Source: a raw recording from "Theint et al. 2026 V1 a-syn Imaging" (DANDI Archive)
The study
The authors inject primary visual cortex (V1) of Thy1-jRGECO1a mice with alpha-synuclein pre-formed fibrils, which seed aggregates like those of Lewy body dementias, or with a control solution. They image the awake mice through a cranial window over the following months, in darkness or during visual stimulation.

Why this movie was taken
It is one of many recordings in the collection, not chosen for what it shows. Mouse 595, awake and head-fixed, 1 month after injection; the file does not say which injection it got. Two-photon imaging of upper layers of V1. jRGECO1a, a red calcium indicator, brightens in neurons and their processes when they fire; it does not report aggregates. Left: fluorescence. Right: the same field as dF/F, rise above each pixel's 30th percentile in this clip, black 0% to white +66%; faint flickering grain is photon noise. By protocol, gratings drifting in one of 8 directions were shown to the opposite eye for 1 s, then 3 s gray; onsets and directions are not in the file. The clip is a 59.6 s excerpt, 150 frames, each averaging 4 raw frames at 10 Hz (0.4 s). Pixels 1.1 µm. Frames were rigidly aligned (shifts up to 15 raw pixels); motion in depth and bleaching are uncorrected. The picture may be rotated or mirrored.

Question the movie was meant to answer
How active are V1 neurons while the mouse views gratings, and does alpha-synuclein pathology affect this activity?

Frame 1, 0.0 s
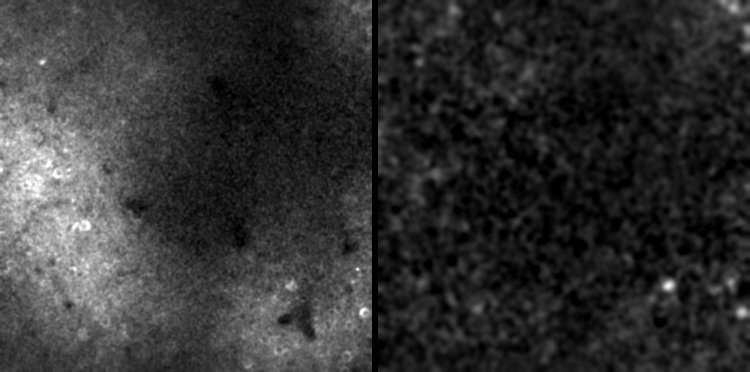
This is a patch of upper-layer visual cortex in an awake mouse, where excitatory neurons (the main cells expressing Thy1-driven jRGECO1a) sit in a dense mesh of dendrites and axons, the neuropil. When a neuron spikes, calcium enters through voltage-gated channels, binds the indicator and brightens it. In other Thy1-jRGECO1a mice, V1 signals fall by half in about 110-180 ms after a response [PMC6181368], so each 0.4 s frame blurs individual spikes together, and a cell that stops firing can go dark within one frame. Some cell bodies appear as rings because the indicator is kept out of the nucleus. Blood vessels carry no indicator, and probably make the small dark branched gaps; the broad dim centre may lie under a larger surface vessel or have less indicator, so weak signal there does not prove silent neurons.

In mouse V1, many neurons prefer particular orientations or directions, so a grating normally recruits a sparse subset. The experiment asks whether seeded alpha-synuclein aggregation, which could disturb synapses and excitability, changes this activity; this mouse's injection is unknown.

At the start the network is mostly quiet. One cell beside the branched vessel and a ring-shaped cell near it stand clearly above baseline, with a few weaker spots in a far corner. The neuropil shows only faint patches, close to photon noise. Whether a grating is on is unknown.

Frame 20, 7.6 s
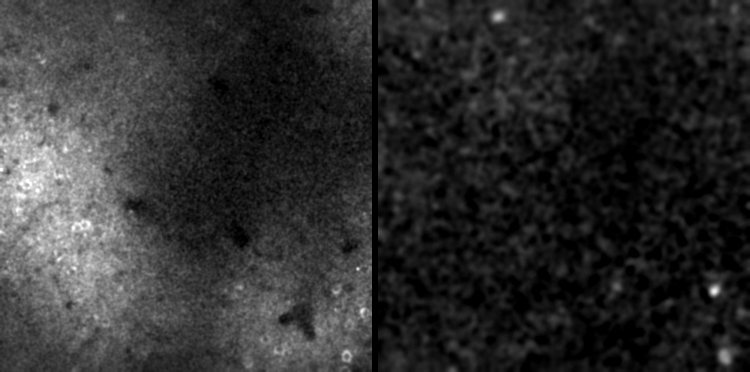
Activity passes among small, changing sets of neurons, and once the whole patch surges together. The two cells active at the start are back near baseline by 1.2 s, while a cell farther along the same edge brightens moderately. From 2.0 to 3.2 s a ring-shaped neuron beyond the branched vessel is strongly active, with weaker cells elsewhere. Neuropil everywhere then climbs about 13% above baseline at 3.6 s, eases at 4.0 s and reaches 16% at 4.4 s, as expected when shared input reaches many dendrites and axons at once. A small compact cell toward the far corner brightens at 0.8 s and again at 4.8 s. The edge cell fires once more at 6.4 s, more strongly. Now a neighbour that was only faint at 2.4 s is bright, and the small cell at the opposite border, also active at 2.4 s, has returned.

These recurrences could reflect cells driven again by gratings, or spontaneous firing linked to arousal or running; without stimulus times, neither can be chosen. From 5.2 to 6.0 s the whole patch lies 4-9% below baseline. Baseline here is a low level of tissue that is never silent, so the neuropil may simply be less active; vessel gaps and rings keep their form, so depth movement is not required, though a small shift is possible.

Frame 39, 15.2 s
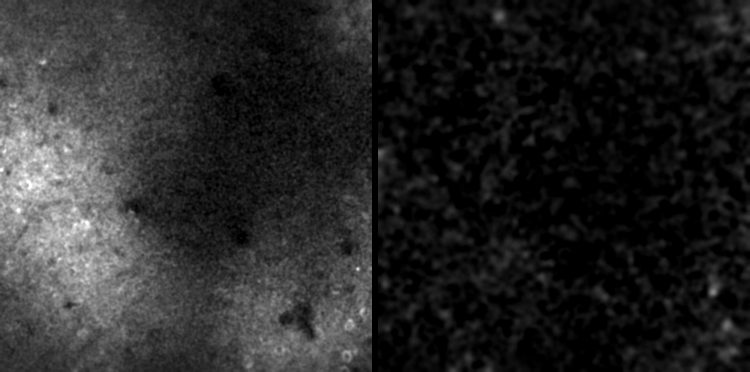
The network engages widely again near 8 s, then returns to sparse, shifting activity. Neuropil rises about 12% at 8.0 s, most on the side away from the branched vessel, and is still 10% up at 8.8 s with several scattered cells modestly bright. This follows the 4.4 s rise by about one grating cycle. The small compact cell toward the far corner keeps the same beat, active at 0.8, 4.8, 8.4 and, more weakly, 12.8 s. Both would suit drive by each grating, although the neuropil rises only weakly near 12 s.

Other cells follow their own timing. The cell bright at 7.6 s fires again at 10.0 s and the edge cell of 6.4 s at 10.4 s; by 10.8 s the ring-shaped neuron beyond the branched vessel is brightest, and at 11.2 s another beside it is active too. Their surroundings rise only slightly, so this fits calcium entry from spiking in each cell. By 12.8 s that group has faded and a neuron across the field is active. At 13.2 s the ring and a corner ring beyond it are bright, and at 14.0 s a ring-shaped cell beside the branched vessel.

Now the patch is nearly quiet, with faint signals in the group by the branched vessel and the small opposite-border cell.

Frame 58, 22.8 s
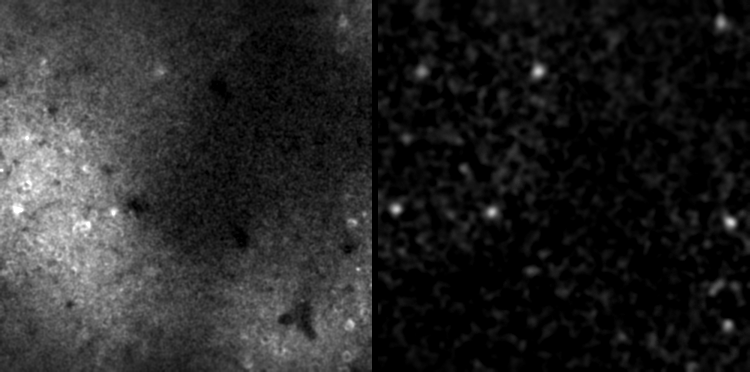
Firing keeps moving between small sets of neurons, then spreads to a scattered group while the neuropil stays quiet. At 16.4 s several cells rise weakly together with the whole neuropil, by about 10%. From 17.2 to 17.6 s a ring-shaped cell in the corner near the branched vessel, then also an edge cell, are strongly active, with another ring beside the vessel weaker. By 19.2 s a neighbour of the corner ring is brightest, so adjacent neurons fire at different times.

The neuropil rises 10-11% again from 20.0 to 20.8 s. With the rises at 4.4, 8.0 and 16.4 s, this keeps to the 4 s grating cycle, and the compact cell toward the far corner has now been active in all six cycles, most recently at 16.8 and 20.8 s. Grating drive is therefore becoming more likely than chance arousal. From 21.2 s the surroundings return to baseline, yet several cells stay active, including one near the edge cell of 17.6 s and one bordering the dim centre.

Now both persist as more cells across the patch are bright, about seven in all. Their low surroundings favour local spiking over a field-wide brightness change. Because they fire between neuropil rises, they may be responding to the gray interval or firing spontaneously rather than following the grating.

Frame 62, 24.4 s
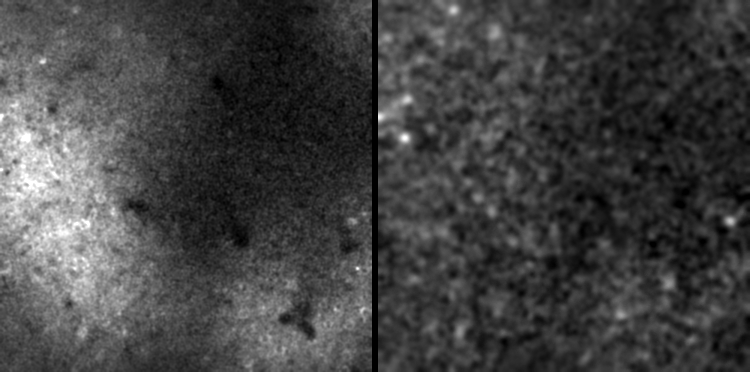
The scattered group switches off within about a second, and the patch then moves into a broad neuropil rise. At 23.2 s most of its cells have dimmed, but the one bordering the dim centre peaks and ring-shaped neurons beside the branched vessel brighten, so the group's members do not fire in step. By 23.6 s only weak traces remain. The cell on the border nearest the branched vessel dims by 23.2 s, is gone at 23.6 s and returns at 24.0 s; with this indicator's fast decay, a pause in spiking is enough to explain that.

At 24.0 s an edge neuron across the dim centre, in the brightest neuropil, fires strongly as the rise begins; this is the edge group I follow from here. Now the neuropil stands about 15% above baseline everywhere, a little more beyond the edge group, and two neighbours join that neuron. The cell beside the branched vessel that was bright at 0.0 s is active again. In other recordings, V1 neuropil answers drifting gratings more reliably than single cells and in concert across the surface [PMC5519560], because it pools many dendrites and axons. This rise comes 4 s after 20.0-20.8 s and 8 s after 16.4 s, which strengthens the case for grating-locked drive, though the onset times are unknown.

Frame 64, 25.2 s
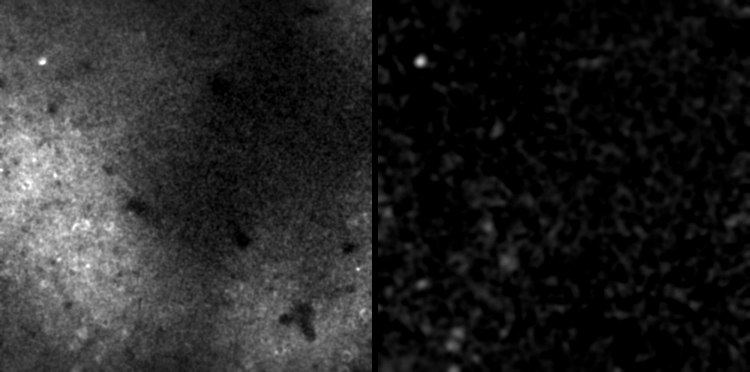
The neuropil rise ends within 0.8 s, returning the patch to about baseline. It falls from 15% to 9% and then to zero, a pace that calcium clearance and this indicator's fast decay can produce once shared input stops. Ring-shaped cells and small vessel gaps stand out a little more against the dimmer neuropil, but they keep their form, so I see no clear change of imaging depth.

The edge group drops out by 24.8 s, leaving one weak member. The compact cell toward the nearby corner, barely above its surroundings at 24.4 s, then becomes the brightest in the patch, while two near the branched vessel brighten and fade by now. It stays bright as its surroundings fall, which favours its own spiking. This is its seventh 4 s cycle in a row, each time peaking 0.4-1.2 s after a multiple of 4 s, so it behaves like a cell, or a dendrite cut across, driven by the gratings. It trails the neuropil's peak slightly, perhaps because the cell integrates input before it fires, or simply because its burst lasts longer.

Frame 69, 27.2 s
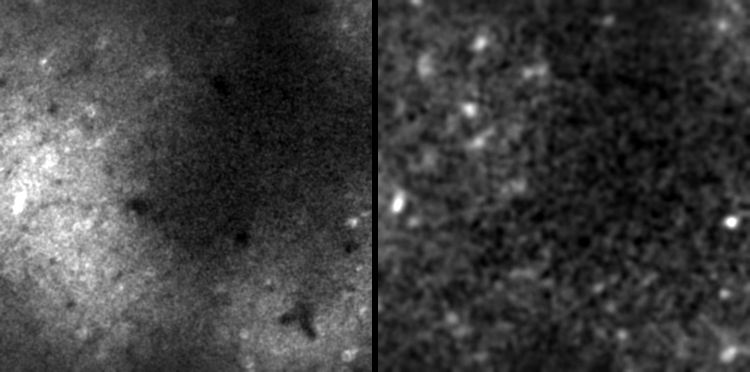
The patch passes from a shallow low to broad, strong activity within about a second. The compact cell loses most of its signal by 25.6 s, which the indicator's fast decay allows once spiking stops. The neuropil sinks to about 6% below baseline at 26.0 s and recovers from 26.4 s. One edge-group cell still stands out from 25.6 to 26.8 s, strongest at 26.0 s when the tissue is dimmest, which favours its own spiking.

From 26.4 s, a neuron bordering the dim centre brightens, joined at 26.8 s by several cells. By now different neurons lead: a cell touching that edge cell fires strongly, as do one near the opposite border, the corner ring near the branched vessel, and several beyond the edge group. The neuropil has risen 14% above baseline, so shared input is plausible. Rings near the edge group look slightly less distinct, so a small movement may help reveal some cells, although the vessel gaps hold their form. The rise begins only about 3 s after 24.0-24.4 s and so starts ahead of the 4 s cycle; spontaneous activity or arousal could have added to any grating response.

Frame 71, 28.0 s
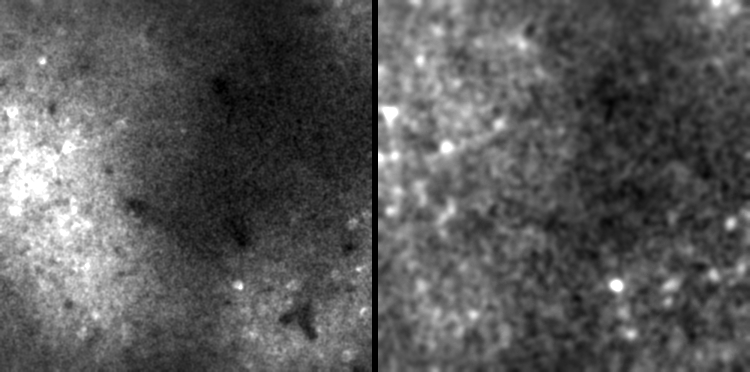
The patch surges into its strongest neuropil rise so far, while the leading neurons change almost completely. At 27.6 s the cell touching the edge-group cell stays bright and several neurons beyond it persist, but the corner ring and the small opposite-border cell have faded; the neuropil eases only slightly, to about 11% above baseline. Within 0.4 s it jumps to 26%. The rise covers the whole patch, about 33% beyond the edge group and 22% around the branched vessel. A neighbouring edge neuron and a compact cell near the branched vessel become brightest, and the border cell returns weakly. A thin process, probably a dendrite, lights up through another bright spot, consistent with calcium entering along it.

Many dendrites and axons sharing input would produce such a rise, and the compact corner cell is active again with it. The peak comes 4 s after 24.0-24.4 s, so it keeps the grating cycle even though the build-up began early. The cell touching the edge-group cell is now hard to separate from its bright surroundings rather than plainly silent. The vessel gaps keep their form, so a large depth shift is unlikely, although a small one could have helped expose the thin process.

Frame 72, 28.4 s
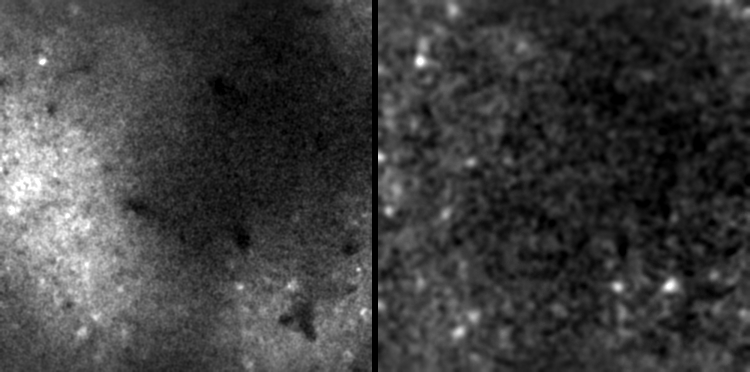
The broad neuropil rise halves within 0.4 s, from 26% to 14% above baseline, leaving a few separately active neurons. The bright edge neuron, the bright spot and the thin process running through it all vanish together, as does the small opposite-border cell. In other Thy1-jRGECO1a mice, V1 signals halve in 110-180 ms [PMC6181368], so a brief burst can fade almost completely between frames; the joint loss suits shared input ending. Vessel gaps and ring patterns remain recognisable, so depth movement is not needed to explain it, though a thin process would be the first thing lost in a slight shift.

Some cells go against the general fall, which favours their own spiking. Next to the branched vessel, the cell bright at 0.0 s strengthens as the compact cell near it fades only partly, and the compact corner cell beyond the edge group strengthens with a short extension, perhaps a dendrite. Both were also active just after 24.0 s, as expected of cells answering each grating. Two adjacent cells farther along also stand out. The response therefore outlasts the neuropil peak in a small subset.

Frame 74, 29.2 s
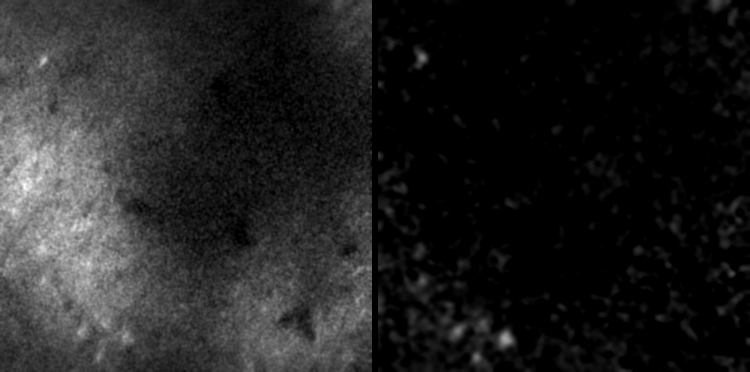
A small local group of neurons fires, then the mouse probably moves and the readout is briefly lost. At 28.8 s three or four neighbours at the border of the dim centre, only one of them faintly active before, brighten together while the general neuropil, still 11% above baseline, is falling. Spiking from shared local input would fit. The adjacent pair strengthens and a third cell joins nearby, while beside the branched vessel the compact cell disappears and others light up. This is among the most populated moments so far, with about fifteen cells standing out.

By now the patch has dropped to a few percent below baseline, and cells are drawn out into parallel slanted streaks. Silencing could lower the signal but could not smear cells; fast brain motion, within the plane and probably in depth, can. Running, grooming or a startle are possible causes, but behaviour is not shown. The third cell remains brightest, with weak traces of the pair and of the compact corner cell. With this fast indicator, that suggests they kept firing into the frame rather than leaving a slow tail. The others' disappearance says little about their firing.

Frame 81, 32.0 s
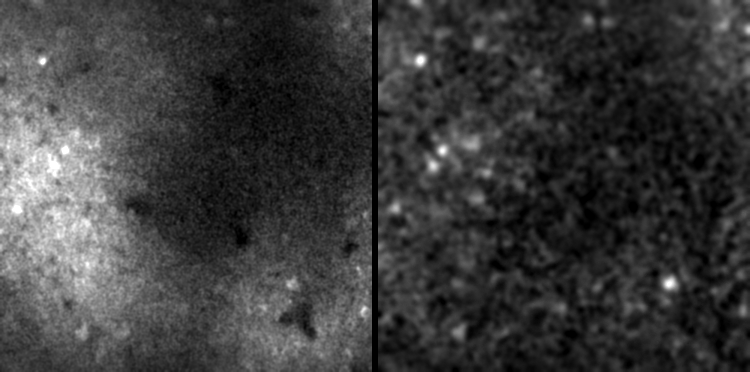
The patch comes through a second bout of brain movement, and scattered firing becomes readable again as the neuropil rises. From 29.6 to 30.4 s most of the tissue stays slightly below baseline, yet one neuron in the extreme corner brightens, peaks at 30.4 s and is nearly gone by 31.2 s; against such dim surroundings, that favours its own spiking. Cells smear and the tissue's fine pattern is disturbed from 30.4 s, worst at 31.6 s, when bright cells become slanted streaks, so dimming in this stretch says little about firing. The compact corner cell and a cell at the adjacent edge are nevertheless bright at 31.2 s.

Now the compact cell is sharp and bright, the edge cell is weaker, and a neighbouring pair in the brightest neuropil and the grating-timed neuron beside the branched vessel are active. The compact cell has been above its surroundings for most of the last 4 s, longer than in any earlier cycle. If the mouse was running, arousal could have raised its gain, as in other V1 recordings, but behaviour is not shown. The neuropil has risen to 12% above baseline, 4 s after 28.0 s, continuing the spacing expected of gratings, though recovery from movement could add to it.

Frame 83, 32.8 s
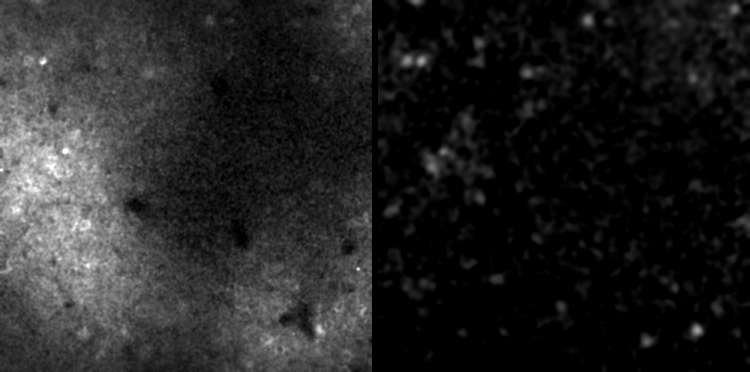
The neuropil rise ends within 0.8 s, and the patch returns to about baseline while a few neurons remain active. The compact corner cell stays bright at 32.4 s as an adjacent neuron joins it; by now the first has dimmed and the two are about equal. The neighbour's persistence against darkening surroundings favours spiking, perhaps from shared input. A cell at the edge of the brightest neuropil brightens and fades within the same interval, while the pair there dwindles to a diffuse patch.

Beside the branched vessel, the bright neuron vanishes within 0.4 s and another appears right against the vessel, persisting now. The vessel keeps its form through the swap, and the indicator decays fast enough for one cell to stop and its neighbour to start between frames, so this is best read as firing passing between two cells.

The rises peaking near 24, 28 and 32 s each last about a second, roughly the grating's duration, and each is followed by a fall. That is what a brief, shared visual drive would do. Movement is evident only around 29-32 s, so it cannot account for all three, though gratings could still help trigger movement.

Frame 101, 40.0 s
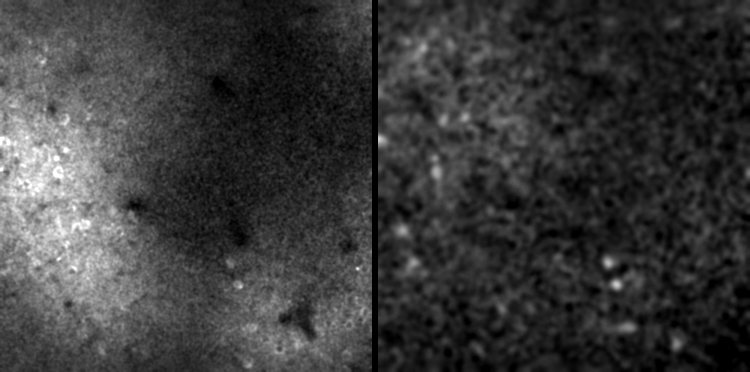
Activity keeps passing between neighbouring neurons while the neuropil swings low, high, low and high again. At 33.2 s everything sits about 15% below baseline and is recovering by 34.0 s, when a neuron by the small vessel gap bordering the dim centre stands out; it fires strongly from 34.4 to 35.2 s. That rise against dim surroundings favours its own spiking. By 36.4 s edge-group neurons lead and the neuropil rises about 7%. After another low, deepest at 37.2 s, a different, ring-shaped neuron touching that cell's position fires strongly at 38.8 s, again showing that adjacent cells fire at different times.

Now that ring has faded, an adjacent pair between the central vessel gap and the branched vessel is active, and neuropil has risen 11%, most around and beyond the edge group. This comes 8 s after 32.0 s, with the 36.4 s rise midway, so the 4 s grating cycle continues. The lows dim bright and dark tissue in proportion while rings and vessel gaps keep their form. They look more like neuropil falling quiet between responses than like loss of focus, though a small depth shift cannot be ruled out.

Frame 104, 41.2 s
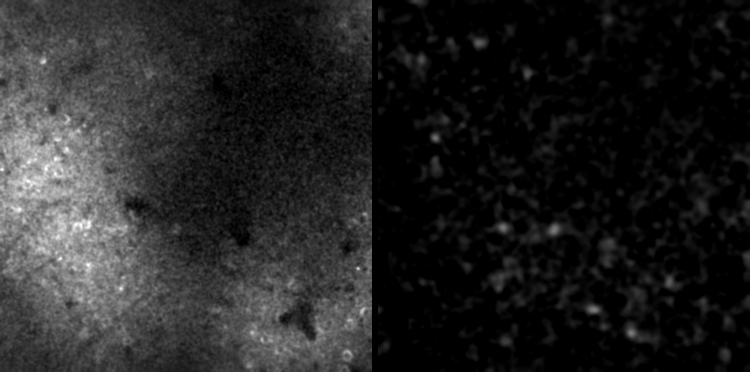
The neuropil rise at 40.0 s fades in two steps, to 4%, back to 9%, then to baseline, and activity passes to cells beyond the edge group. At 40.4 s an adjacent pair there brightens, one of them the compact corner cell's neighbour. By 40.8 s the pair has weakened and a neighbour fires more strongly, consistent with spiking at different times. Of the pair between the vessels, only one cell outlasts the first dip.

An elongated bright spot in the edge region, with a thin extension at 40.4 s that is probably a dendrite, stays active throughout and is only weak now. Lasting about a second, it outlives the indicator's own decay, so the cell probably kept firing.

The last fall, about 10% within 0.4 s, takes most cells with it. A ring near the branched vessel stands out against the dimmer tissue, but vessel gaps and rings keep their form, so the fall fits shared input ending. Similar falls followed the 24.0, 28.0 and 32.0 s rises, about a second after each began, as a repeated brief stimulus would predict.

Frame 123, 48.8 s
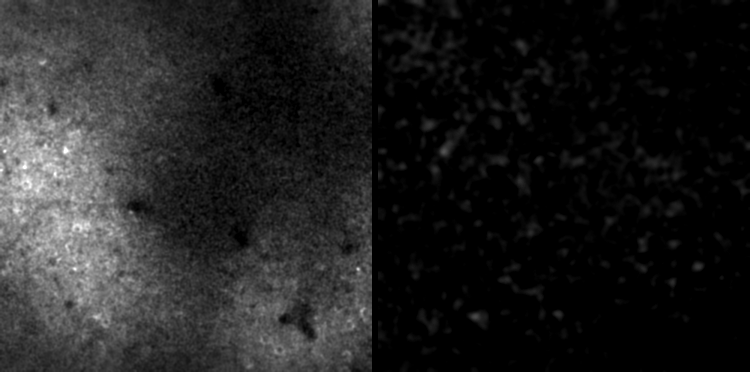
Single neurons carry most of the activity while the neuropil rises only modestly, before the patch ends almost quiet. At 42.4 s faint neuropil activity lies mainly around the branched vessel; an edge neuron fires strongly at 42.8 s, and by 43.6 s a ring-shaped cell beside that vessel is active. Around 44.0-44.8 s the two cells that have kept the 4 s beat, the one beside the branched vessel and the compact corner cell, fire on time although the neuropil hardly rises. By 44.8 s a neuron near the opposite border's small vessel gap fires strongly too. At 45.6 s three edge neurons are the brightest in the patch, and two are still active at 46.0 s. By 46.4-46.8 s a neighbour of the earlier ring and the corner ring lead, so adjacent neurons again fire at different times. The extreme-corner neuron then strengthens until 47.6 s and is gone now.

The broadest rise, about 7% at 46.8 s, falls off the 4 s spacing, and at 48.0 s the patch is 8% below baseline instead of rising. The two timed cells thus fire near 44 s but the neuropil misses both cycles. Responses may depend on grating direction or on the animal's state. Vessel gaps keep their form, so the final quiet is more likely low activity than lost focus.

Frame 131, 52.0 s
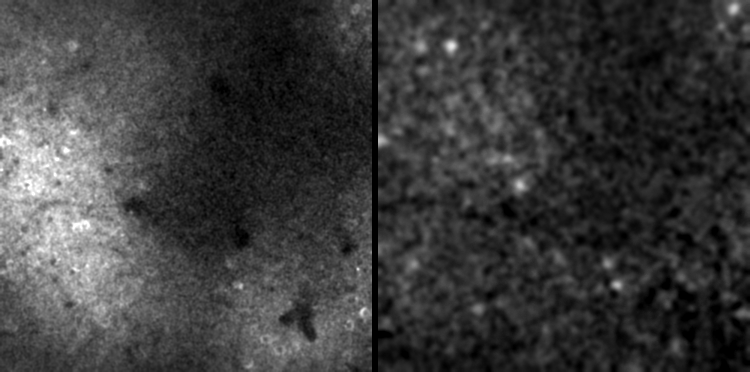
The patch recovers from a field-wide low through local firing, then enters a new neuropil rise. The tissue lies 10% below baseline at 49.2 s, but by 50.0 s a ring-shaped neuron beside the branched vessel is strongly active, with its neighbour weaker and an edge-group cell moderately bright. The first ring dims by about a quarter at 50.4 s while the neighbour holds, and both are near baseline by 50.8 s. Both rings stay sharp as they fade, so this is calcium falling in cells that remain in focus. Because the indicator halves in well under 0.4 s, the slow first step means both cells were still spiking at 50.4 s, and the sharp second step marks the end of firing.

Activity then moves to two cells farther along, toward the dim centre, by 51.6 s. One disappears within 0.4 s, while the one beside the small vessel gap persists as neuropil rises 12%, most around and beyond the edge group, and scattered distant cells brighten. This comes 12 s after 40.0 s, so after two weak cycles the 4 s spacing returns. The vessel gaps look the same through the rise, which supports a real increase in activity.

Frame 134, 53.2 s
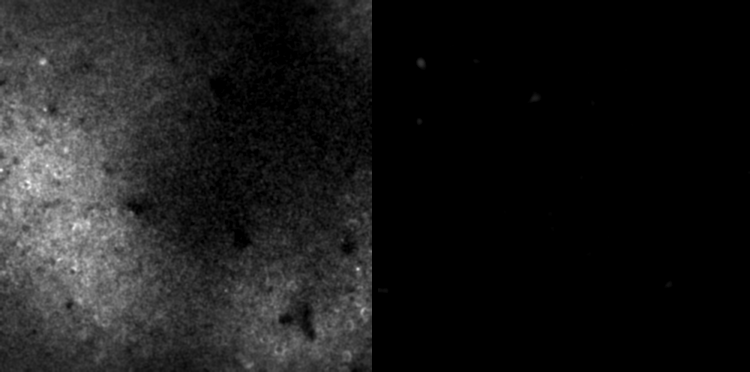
The neuropil rise mostly ends within 0.4 s and firing condenses into a local cluster, before the patch drops steeply. By 52.4 s the cell beside the small vessel gap has faded and the brightest of the distant cells is almost gone, while a neuron beyond the edge group becomes active. At 52.8 s that signal strengthens into two lobes, probably the compact corner cell firing on its usual beat and a cell touching it, and about four neighbours join while the neuropil stands only 6% above baseline. This favours local spiking, probably through shared input.

Now only the compact cell stays clearly above baseline, with weak traces of one neighbour and a cell farther toward the dim centre. The patch has fallen from 6% above to 13% below baseline in one frame, the steepest fall so far. The indicator decays fast enough to lose most of an evoked signal in that time, and baseline is not rest, so a sudden end of neuropil activity could do this. Bright and dark tissue dim in proportion, and cells stay compact with vessel gaps unchanged, unlike the streaks at 29.2 s. A depth shift therefore has no direct support, though the fall is so large that something besides calcium may contribute.

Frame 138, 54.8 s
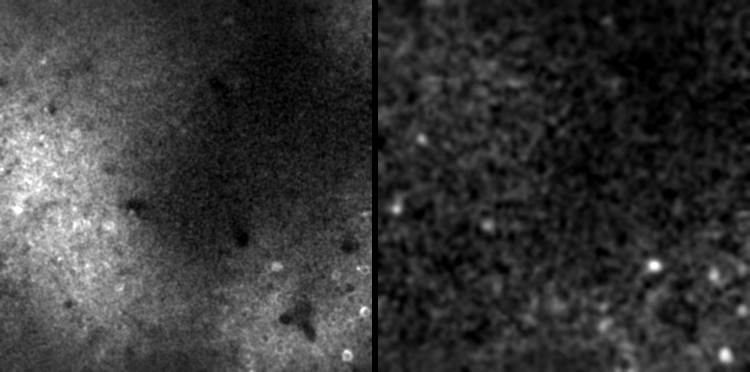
The patch sits in a field-wide low for about a second, then recovers within 0.8 s into scattered firing. The compact corner cell is quiet again by 53.6 s, and through 54.0 s almost nothing exceeds baseline. At 54.4 s most tissue returns only to around baseline, but an edge cell already brightens and is stronger now, which suits spiking carried across two frames.

Now neuropil has risen 10% above baseline, and a compact neuron between the central vessel gap and the branched vessel becomes brightest within one frame. The corner ring also fires strongly, with weaker cells beside the branched vessel and by the small gap bordering the dim centre. The corner ring was already visible while dim, so calcium entry from spiking is convincing there. The compact neuron was not, but this indicator brightens and fades fast enough for a burst to appear in a single frame, and the branched vessel keeps its form. This rise starts only 2.8 s after 52.0 s, about a second ahead of the 4 s cycle, as the build-up before 28.0 s also did. Ongoing activity between gratings could do this.

